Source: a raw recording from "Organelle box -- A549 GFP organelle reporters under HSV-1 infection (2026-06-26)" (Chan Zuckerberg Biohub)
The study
Live A549 human lung adenocarcinoma cells, each well carrying one GFP-tagged organelle marker, are left uninfected or infected with mCherry-tagged herpes simplex virus 1 (HSV-1) at MOI 3 and imaged on a spinning-disk confocal.

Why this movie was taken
It is one field of infected well B3, among 32 infected fields (wells B3, C3) and 9 uninfected fields (well A3) with this marker. Nobody chose it for what it shows. Fields of one well may overlap and are not independent replicates. Four panels show the same field: top left, GFP-tagged SLC3A2, a plasma membrane marker (maximum projection, which may not span the cells' whole depth); top right, label-free phase; bottom left, the virus's mCherry, which fills infected cells; bottom right, Hoechst (DNA). The last three are single planes. Seven frames, at 0, 3, 6, 9, 12, 15 and 18 h after virus was added; cells can move, divide or detach unseen between frames. Scale 0.352 µm per pixel. Contrast is fixed, fluorescence has gamma 0.7, and the brightest parts can saturate. Bleaching, drift and focus are not corrected.

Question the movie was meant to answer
What, if anything, changes in the membrane marker, cell shape, viral mCherry signal and DNA stain over 18 h after virus is added?

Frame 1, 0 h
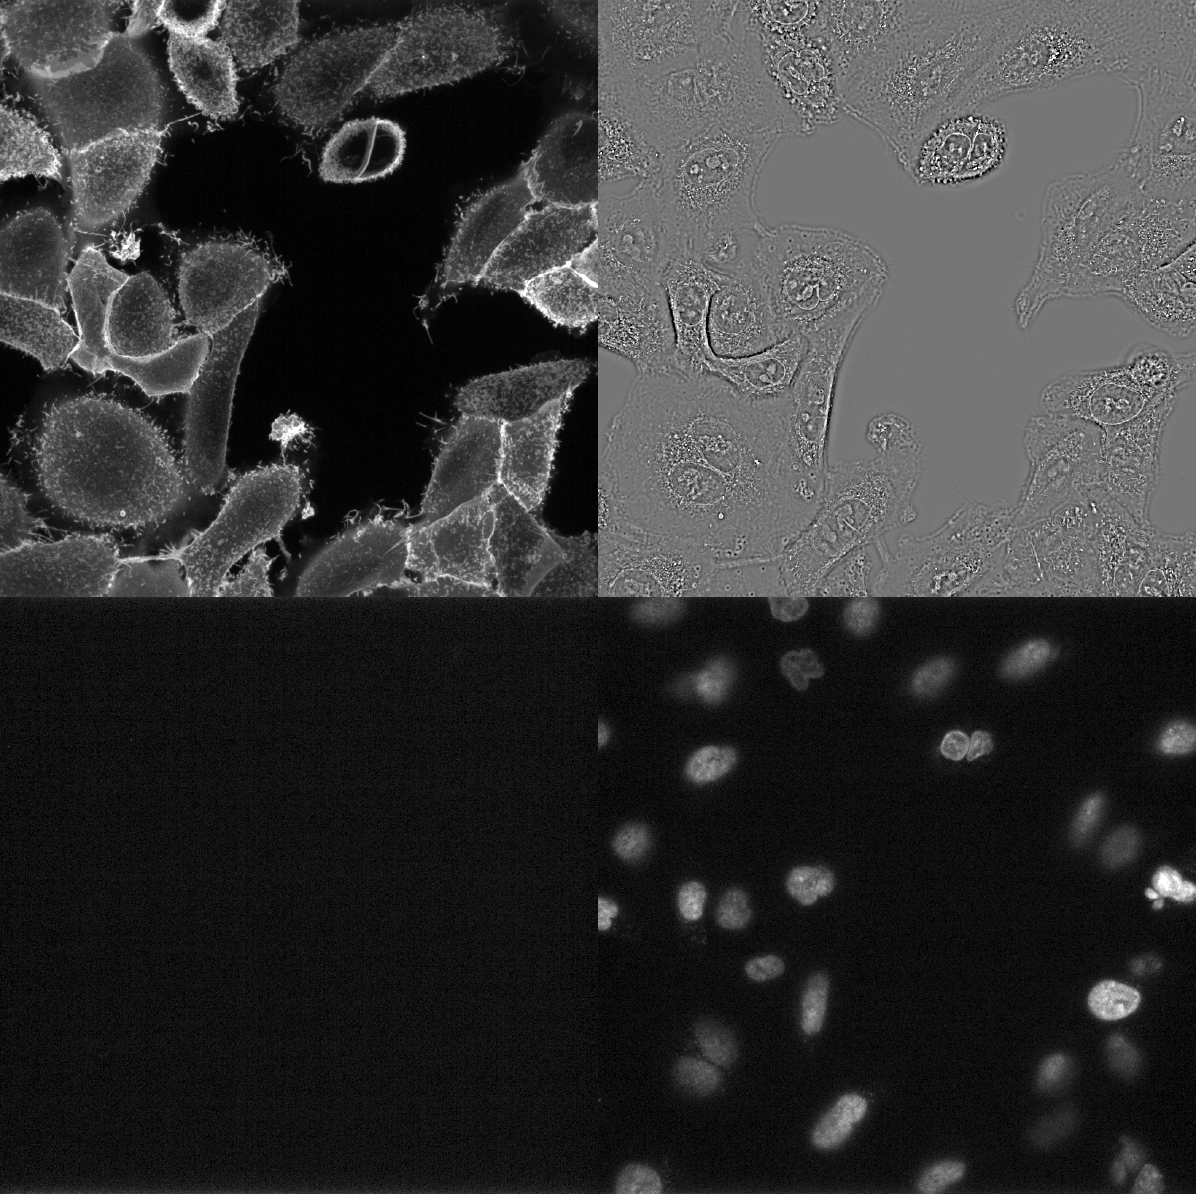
These A549 cells are epithelial-like lung adenocarcinoma cells, growing here as spread islands around open substrate. Their tagged SLC3A2 (CD98 heavy chain) is a surface glycoprotein known to pair with amino acid transporter light chains and to associate with β1 integrins, so it reports both the membrane's shape and the supply of protein to it. It outlines short surface protrusions and fine edge fibres, and is strongest where neighbours abut, partly because two membranes lie together there.

HSV-1 is known to fuse with host membranes, send its capsid to the nucleus, and express genes and replicate DNA there. The experiment asks how that programme alters surface, shape and chromatin. At MOI 3, about 95% of cells should receive an infectious unit if the titre holds for these cells.

The cells still look like a pre-expression baseline. No mCherry rises above background, as expected before viral genes have been expressed, although this cannot show whether virions have bound. Most cells are flat, with oval nuclei and visible nucleoli. Some variation is already present: a compact pair split by a membrane septum, probably recent daughters; a large, apparently binucleate cell; and a lobed and a bright, fragmented nucleus. These features cannot later be credited to infection.

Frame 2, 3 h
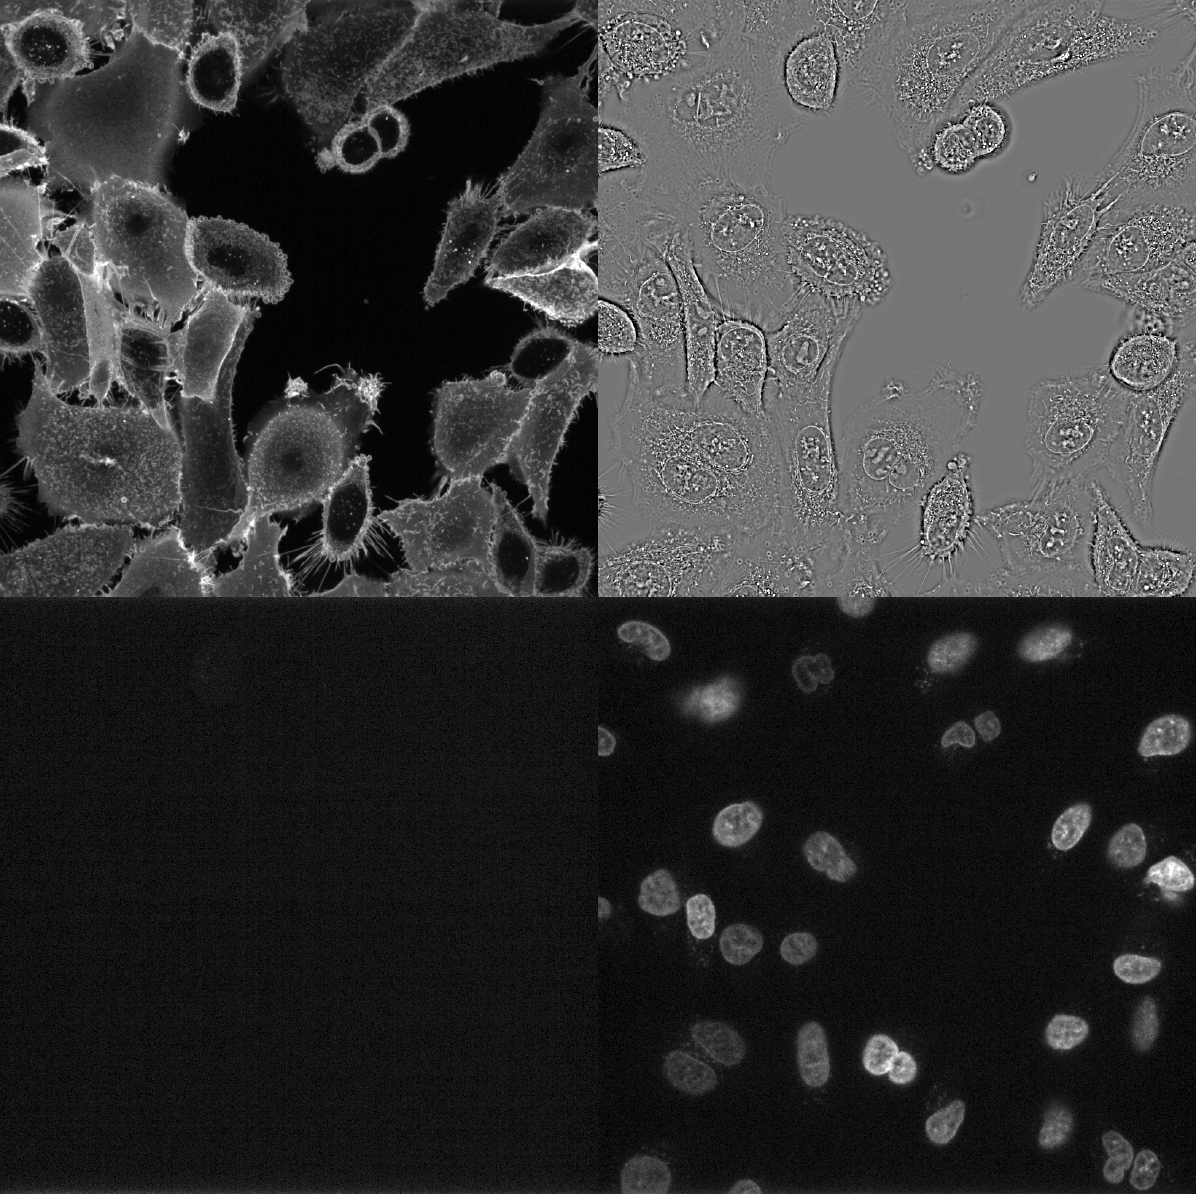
Some cells are pulling in their edges and growing taller, and the islands are loosening. One small cell in the lower island has withdrawn to a compact body, leaving long radial retraction fibres still attached to the substrate. Another has exchanged its fine-spiked margin for beadlike blebs, suggesting locally weakened membrane-cortex attachment or raised contractility. SLC3A2 now forms hollow rings in several compact cells, probably because their tops lie outside the imaged depth rather than because membrane was lost. Several bright contacts have become gaps bridged by fibres.

Ordinary A549 motility is an unlikely cause: three uninfected fields stay almost entirely flat at 3 h, whereas two other infected fields, one from a second well, contract as this one does. Early HSV-1 activity could drive it, although a component of the inoculum or its handling is not excluded. mCherry is only a faint trace in the compact cell with the lobed nucleus, so reporter accumulation trails the shape change. That nucleus is also the one whose chromatin already forms a rim around a paler centre; the other nuclei keep filled, textured chromatin and nucleoli, and look crisper partly because of focus.

The septated pair has a deeper cleft but remains round, so the "recent daughters" reading weakens: normal daughters would usually have respread. The binucleate cell stays flat.

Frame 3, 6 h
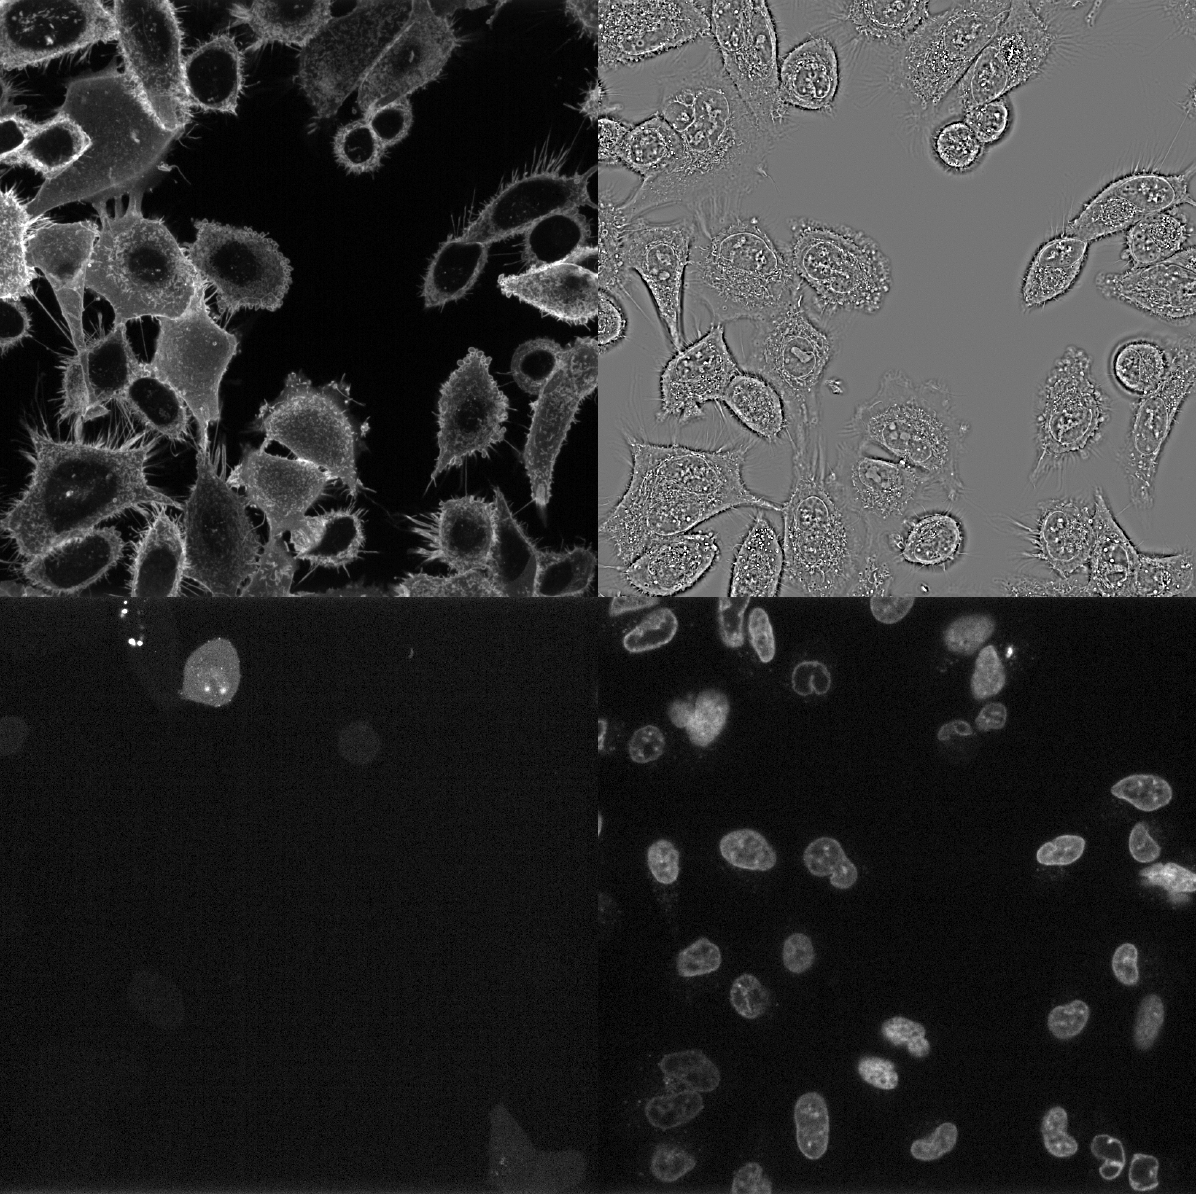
Viral gene expression is now visible, and it is markedly uneven. The compact cell with the lobed nucleus has gone from a trace to strong, cell-filling mCherry; a few others are faint, and most are still undetectable. Cells probably differ in how much virus they received and how quickly it became active. One faint cell near the strong one already holds several intensely bright mCherry bodies, so its reporter is concentrated in compartments or aggregates rather than dissolved. One body of the septated pair is faintly positive and its partner is not, suggesting separate cytoplasms.

Host DNA in the strongly positive cell, and in two weakly positive neighbours in the lower island, now forms a rim around a cleared interior; nuclei near the upper edge, in cells with little reporter, do the same. Expanding viral replication compartments are known to push chromatin outward this way (PMC6832731). About a fifth of nuclei are clearly rimmed, whereas uninfected fields show none.

Retraction has spread: even the binucleate cell has drawn into a spiky polygon, and strands tether neighbours across new gaps. SLC3A2 remains at cell edges. Many retracting cells lack mCherry, so contraction precedes detectable reporter. Uninfected cells are meanwhile spreading into fuller sheets, which ties the retraction to the infected wells, though not to a particular viral product.

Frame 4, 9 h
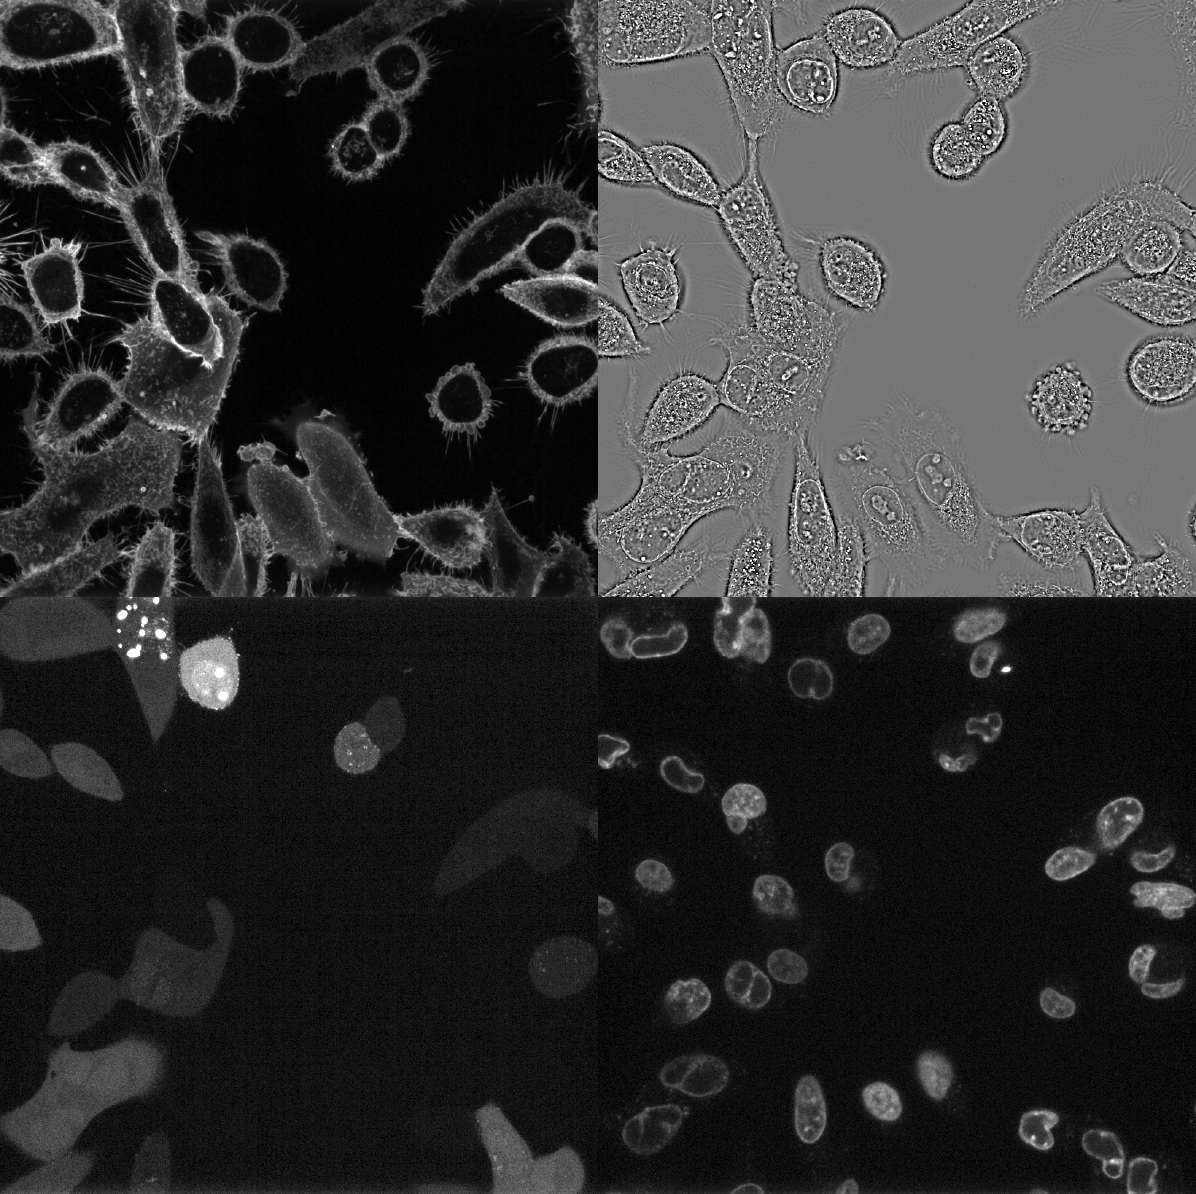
Viral expression has spread from a few cells to most cells in the field: mCherry now fills many bodies that were blank at 6 h, while the early cell has brightened, with intense spots over its nuclear region. Both members of the septated pair are positive but unequal, so timing still differs between neighbours. More positive cells show cleared nuclei with marginated DNA, consistent with expanding replication compartments.

Two places suggest cell fusion, which HSV-1 glycoproteins can cause. At the right, two cells that were separately outlined at 6 h now form one crescent-shaped body: no SLC3A2 boundary divides it, both nuclei lie inside, and mCherry is equally faint along its length. A small rounded cell tucked into its curve keeps its own membrane. In the central island, a faintly positive cell and a blank neighbour likewise appear as one polygon with continuous mCherry, although one nucleus is rimmed and the other stays textured. Overlap or replacement during the unseen three hours remains possible for both.

Shape follows expression loosely. The large spiky polygonal cell at lower left has flattened again while gaining mCherry, whereas a blebbing, mCherry-negative cell has rounded up. Contraction is therefore neither one-way nor a reliable readout of reporter level. SLC3A2 persists at cell surfaces.

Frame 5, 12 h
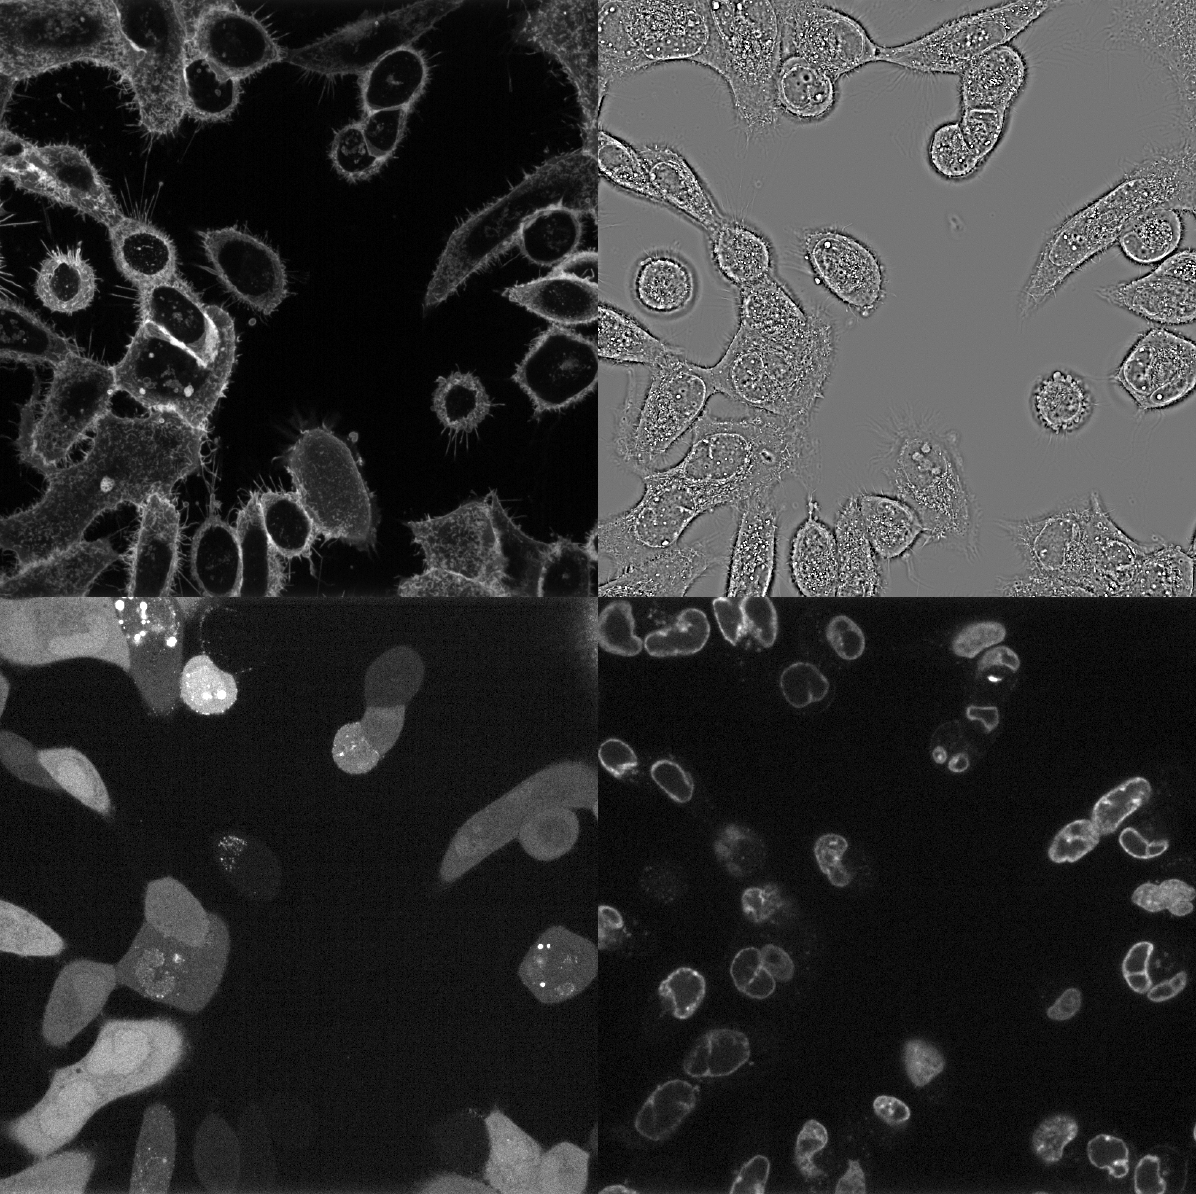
Infection is moving into a late-looking phase in many cells. mCherry brightens strongly in most positive cells, and more nuclei show the chromatin rims expected around expanding replication compartments; both textured nuclei of the large crescent-shaped cell are hollowing. Fine mCherry grains now overlie the rimmed nucleus of the central polygon and the nucleus of a nearby cell whose cytoplasm is still faint. These could mark viral assembly sites or protein aggregates; the tag's fusion partner is not stated.

The polygon's two nuclei now touch without an SLC3A2 boundary, so fusion remains possible. The cell overlapping it has overtaken it in mCherry with a sharp border, and is evidently separate. The septated pair and a newly positive neighbour likewise keep membrane partitions and stepped reporter levels; one pair member's DNA has collapsed into small rings.

An isolated cell without reporter has rounded, and three lower neighbours contract while theirs is only just detectable, whereas a faintly positive cell respreads, again uncoupling shape from reporter level. SLC3A2 still outlines surfaces, with some bright intracellular spots, possibly endocytic, but its brightest membrane is about a quarter dimmer than at 0 h. Uninfected fields hold their level, so infected cells are probably losing or no longer replacing surface protein.

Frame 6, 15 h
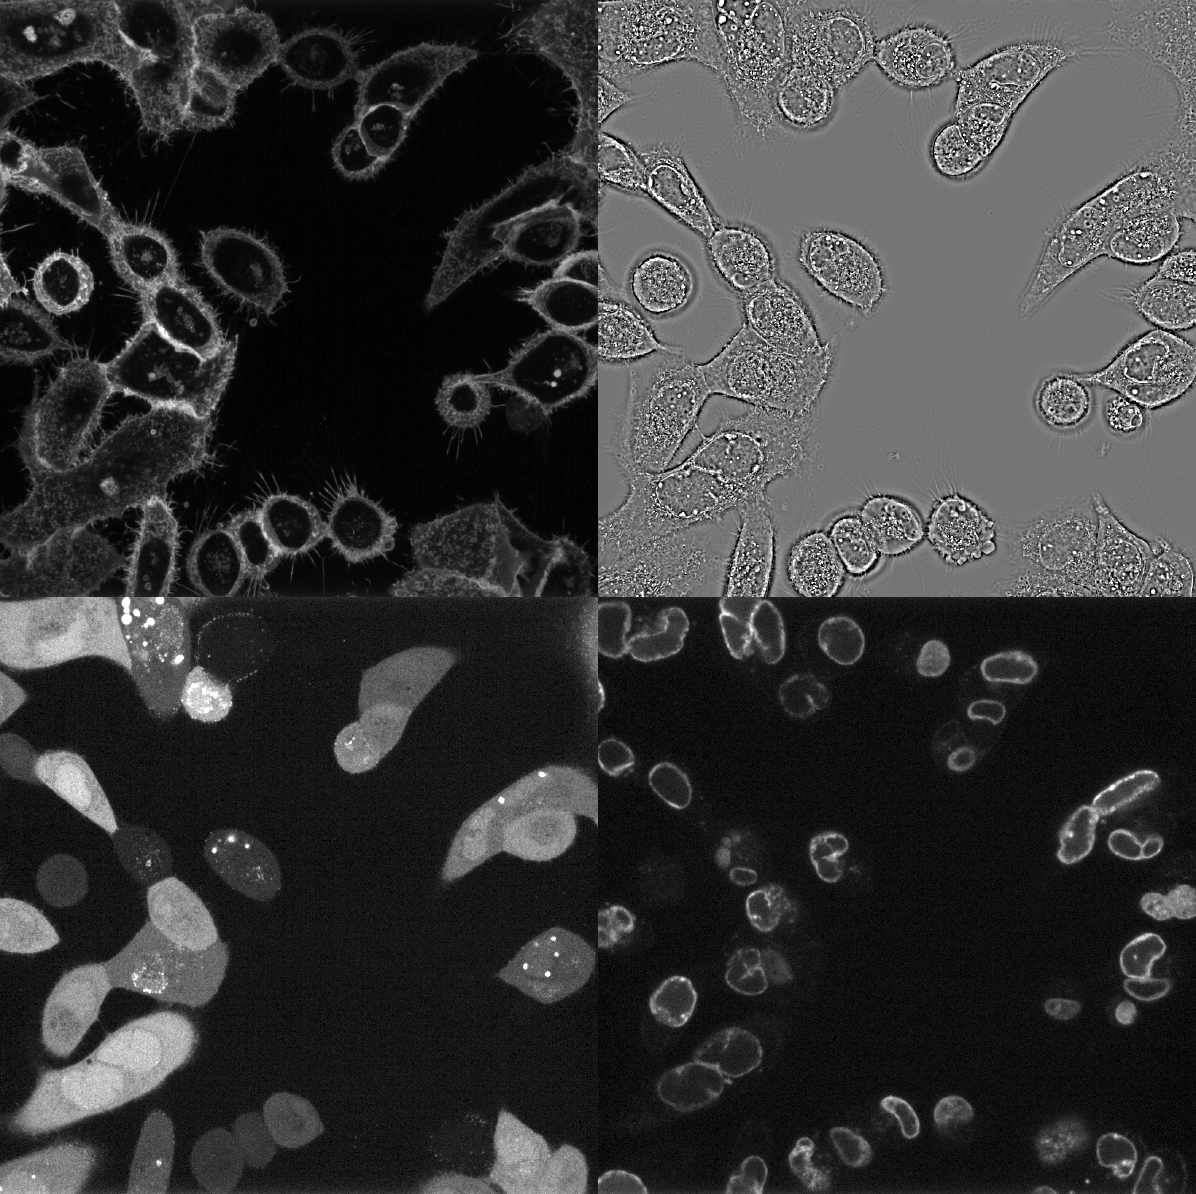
Late infection is deepening in the early cells while slower ones catch up. mCherry rises in most positive cells and appears in two former blanks: the isolated round cell and the small cell above the central polygon, whose DNA now lies in separate clumps and a small ring. In the nearby isolated oval cell, the fine grains over the nucleus have given way to a few large spots and a cluster beside it, while its chromatin has opened into rimmed lobes. That could reflect viral assembly shifting toward the cytoplasm, or aggregates coalescing.

mCherry dots, partial at 12 h, now outline much of an upper cell with little internal reporter but rimmed DNA. They may be particles from its bright neighbour, or its own virions at the surface.

Shape still diverges from reporter: two mCherry-negative cells, one spindle-shaped and one flat, have rounded up, the latter blebbing, whereas the septated pair's neighbour has respread while brightening. SLC3A2 stays at cell surfaces but keeps fading, to about a third below its 0 h level, while internal patches become plainer in several compact cells; no widespread lysis is visible.

